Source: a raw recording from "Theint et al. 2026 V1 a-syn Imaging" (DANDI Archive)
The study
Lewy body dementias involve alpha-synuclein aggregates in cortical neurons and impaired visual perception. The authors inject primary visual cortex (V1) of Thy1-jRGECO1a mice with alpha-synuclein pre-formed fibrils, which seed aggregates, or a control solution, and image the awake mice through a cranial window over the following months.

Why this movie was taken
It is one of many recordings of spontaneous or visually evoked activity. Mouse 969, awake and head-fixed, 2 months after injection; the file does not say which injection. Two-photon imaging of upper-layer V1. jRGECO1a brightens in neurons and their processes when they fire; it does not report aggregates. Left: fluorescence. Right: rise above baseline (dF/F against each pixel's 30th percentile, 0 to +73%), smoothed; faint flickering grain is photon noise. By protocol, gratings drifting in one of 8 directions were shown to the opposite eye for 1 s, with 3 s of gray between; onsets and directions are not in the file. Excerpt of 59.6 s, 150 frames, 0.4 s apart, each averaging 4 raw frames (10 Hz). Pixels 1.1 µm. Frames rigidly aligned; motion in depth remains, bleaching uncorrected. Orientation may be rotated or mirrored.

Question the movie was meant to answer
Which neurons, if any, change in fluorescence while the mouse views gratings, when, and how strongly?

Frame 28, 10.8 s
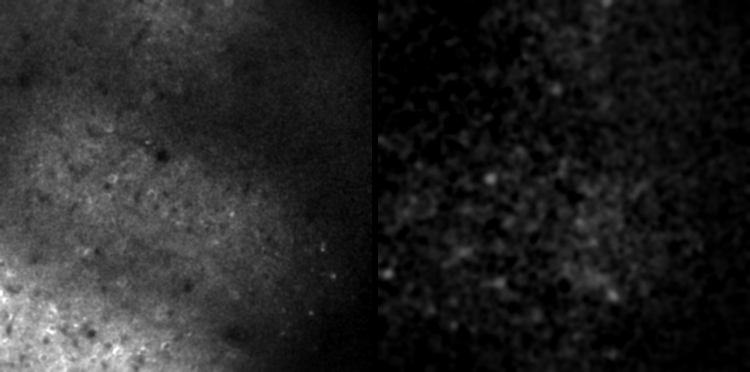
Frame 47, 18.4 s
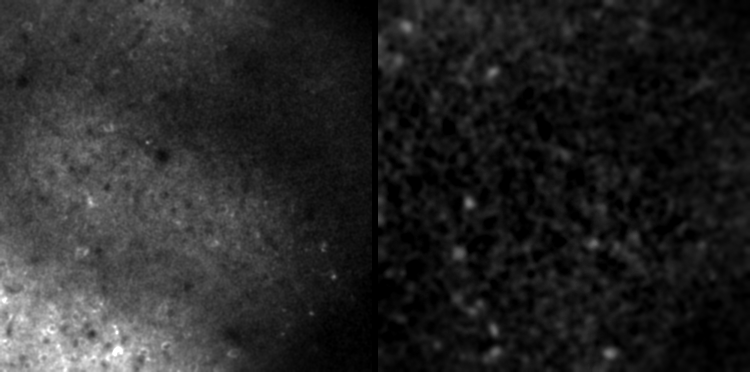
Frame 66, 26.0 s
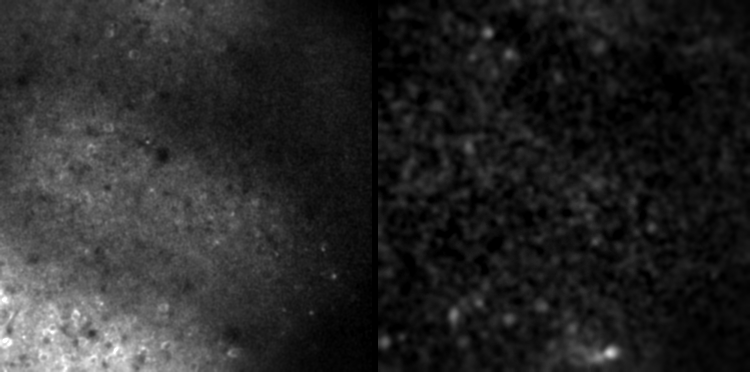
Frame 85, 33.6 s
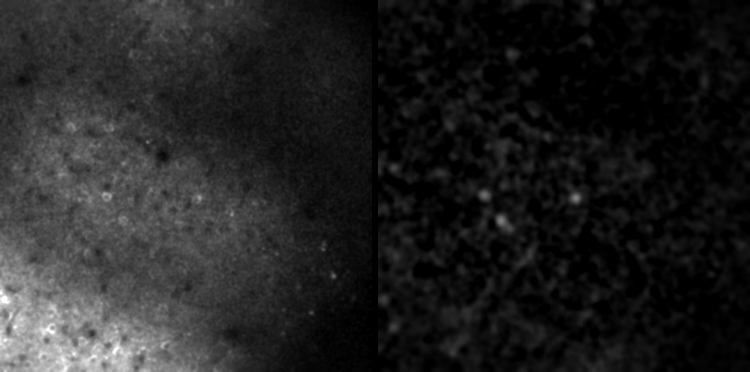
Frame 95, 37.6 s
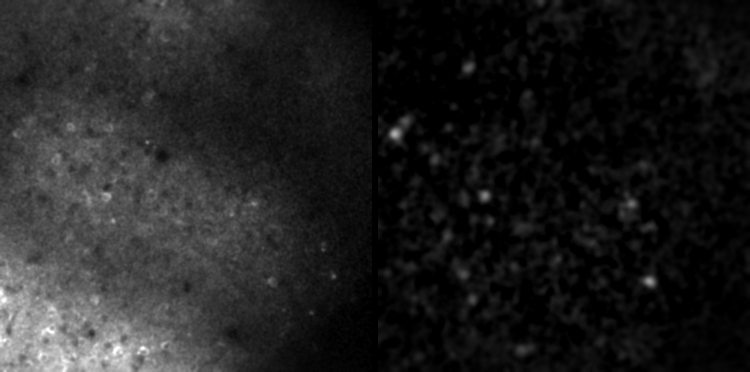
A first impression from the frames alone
A second, slower population rise in each cycle, about 2.4 to 3.2 s after the fast one, which could also change which event is called grating onset. Seen: besides the abrupt rises on the 2.0 + 4n s beat, broad rises recur at about 8.4, 20.8, 24.4, 29.2, 36.4, 40.8, 48.8 and 52.8 s, which is 2.4 to 3.2 s after a beat and follows the dip. They recruit different somata. Upper-margin cells stand out at 8.4, 25.2, 28.8, 40.8 and 49.2 s, and one of them is the brightest there at both 25.2 and 28.8 s. The earlier notes call these recoveries, but several exceed baseline. Inference: V1 may pass through a sequence of fast rise, trough and rebound, with a separate set of cells for each. The rebound precedes the next beat by roughly 1 to 1.5 s, close to the 1 s grating. An alternative is therefore that the slow rise is the grating response and the fast field-wide rise is its offset or the return of gray. Anticipation of a regular stimulus is a third, weaker possibility.

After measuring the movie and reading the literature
Some visual-cortex cells peak between gratings
In this mouse's visual cortex about a third of 235 bright spots follow the four-second grating cycle, and 32 of them are brightest 2.4 to 3.2 seconds after the fast rise, when most of the other locked spots are quiet, although the tissue as a whole only recovers to a plateau and shows no clear second wave.

First, what could not be tested: there is no stimulus log, so neither which event is grating onset nor what drives the late cells is shown. Running and eye movements are unknown.

Visual cortex here follows the 4 s protocol closely. 32.8% of 235 bright spots lock at 4.0 s and under 1% at neighbouring periods; four other grating movies agree and a black-screen movie does not.

The tissue as a whole rises fast, falls to a trough about 1.2 s later and returns to a plateau. The level at 2.4-2.8 s does not exceed that just before the next beat (+0.38+-1.05%; 8 of 14 cycles), so the reader's bumps exist in single cycles but 'recovery' describes the average better than 'second rise'.

The cells do differ. Of 81 locked spots, 37 belong to a fast group and 32 to a late one, with 12 between. Groups chosen on odd cycles keep their timing in even cycles, and hardly overlap: 2 of 32 late spots respond in the fast window. They are not gathered at the upper margin. Against this, the groups were pre-filtered on all cycles; without that filter the late pattern is still repeatable (r=0.65, null max 0.46), but only 5 of 235 spots pass one by one. A late group profile appears in 3 of 4 other grating movies, not in rec_16235978, and single late cells there are few.

I infer, at about 70%, that the fast event is onset. A small middle group rises at 1.2 s, near the end of a 1 s grating, and the late mean climbs gradually. But the middle group is barely above chance (2 of 235 spots; null max 1), and event onsets at 1.2 s are hardly above those at late lags. Direction tuning was not measured; late cells are as sparse over trials as fast ones.

Could processing have made it? The 0.4 s frames and averaging over cells can turn staggered abrupt events into a gradual late rise, so gradualness is a property of the mean. Subtracting surround cannot easily create late cells in this movie (unlocked spots flat), but may contribute in rec_16236091. Image match is flat across the cycle, though one motion episode at 42-46 s was kept. The excerpt holds only 15 cycles. The projection into dF/F was not used for the cell tests.

Nearest in print is PMC10849505, with early and ramping gray-period populations in mouse V1 before any training. Suppression by gratings and late flash responses are also known. What is left as new is little: a longer gray and another mouse line. The source paper could not be opened.

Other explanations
1. Slow late rise is the grating response, fast event its offset or the return of gray (about 15%). Against: late group mean begins to rise about 2.4 s before that supposed offset. For: late cells recur near the right time and timing is only 0.4 s; no log.
2. Actively driven rebound or late reverberation (about 20%). After 17-50 ms flashes V1 shows a 0.4-2 s late response; evident LFP late activity was absent beyond 200 ms flashes. Not separable here from recovery.
3. Anticipation (about 10%). Gray-period ramping is reported, independent of training. Late level does not predict a larger next beat (r=-0.26).
4. Imaging artefact for the cell groups (about 10%). Image match is flat over the cycle and the black-screen movie is negative for locking, but one depth-motion episode was kept. An additive component (+4.6 raw units) accompanies the fast event: out-of-focus neuropil or screen light.
5. Surround subtraction. Unlocked spots are flat in this movie (0.6-0.9%) but rise towards the late lags in rec_16236091 (0.7 to 1.9%), so it may contribute there.
6. Running, pupil or eye movement locked to gratings: untestable.
(Probabilities overlap; several may act together.)

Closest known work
Nearest: PMC10849505 (opened, passages). Two-photon L2/3 mouse V1; in the 800 ms gray between grating sequences one subpopulation is activated about 300 ms after gray onset and a second ramps to the end of gray, already at baseline. Same: separate gray-period populations. Differs: 250 ms elements in 1 s sequences and 0.8 s gray. Left as new here: only the longer 3 s gray and this indicator and mouse line.
PMC4537103 (opened, passages): early (<0.3 s) and late (0.4-2 s) V1 responses to 17-50 ms grating flashes. Same: biphasic. Differs: much briefer stimulus, earlier late phase, both phases in all recorded cells' membrane potential.
PMC7591255 (opened, passages): measures the fraction of V1 cells suppressed by high-contrast gratings relative to gray. Differs: no time course through a long gray.
PMC5519560, PMC7237886, PMC13648356: opened, no matching group in the passages read.

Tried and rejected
Global second peak: not above pre-beat level. Upper-margin concentration: none. Repeating direction order at trial lags 4 or 8: no clear repeat. Mantel matching of trial patterns across phases: adjacent windows correlate, late with fast does not (-0.04) in the main movie; rec_16236091 correlates at all lags, so not used. Screen light as a clock: additive component decays and is not a 1 s square. Strict single-cell tests: few late and hardly any middle cells. Lag zero in each other movie was set by me from its own fast rise, which is weak in rec_16236091 and rec_16236290 (global fold p=.019 and .015).

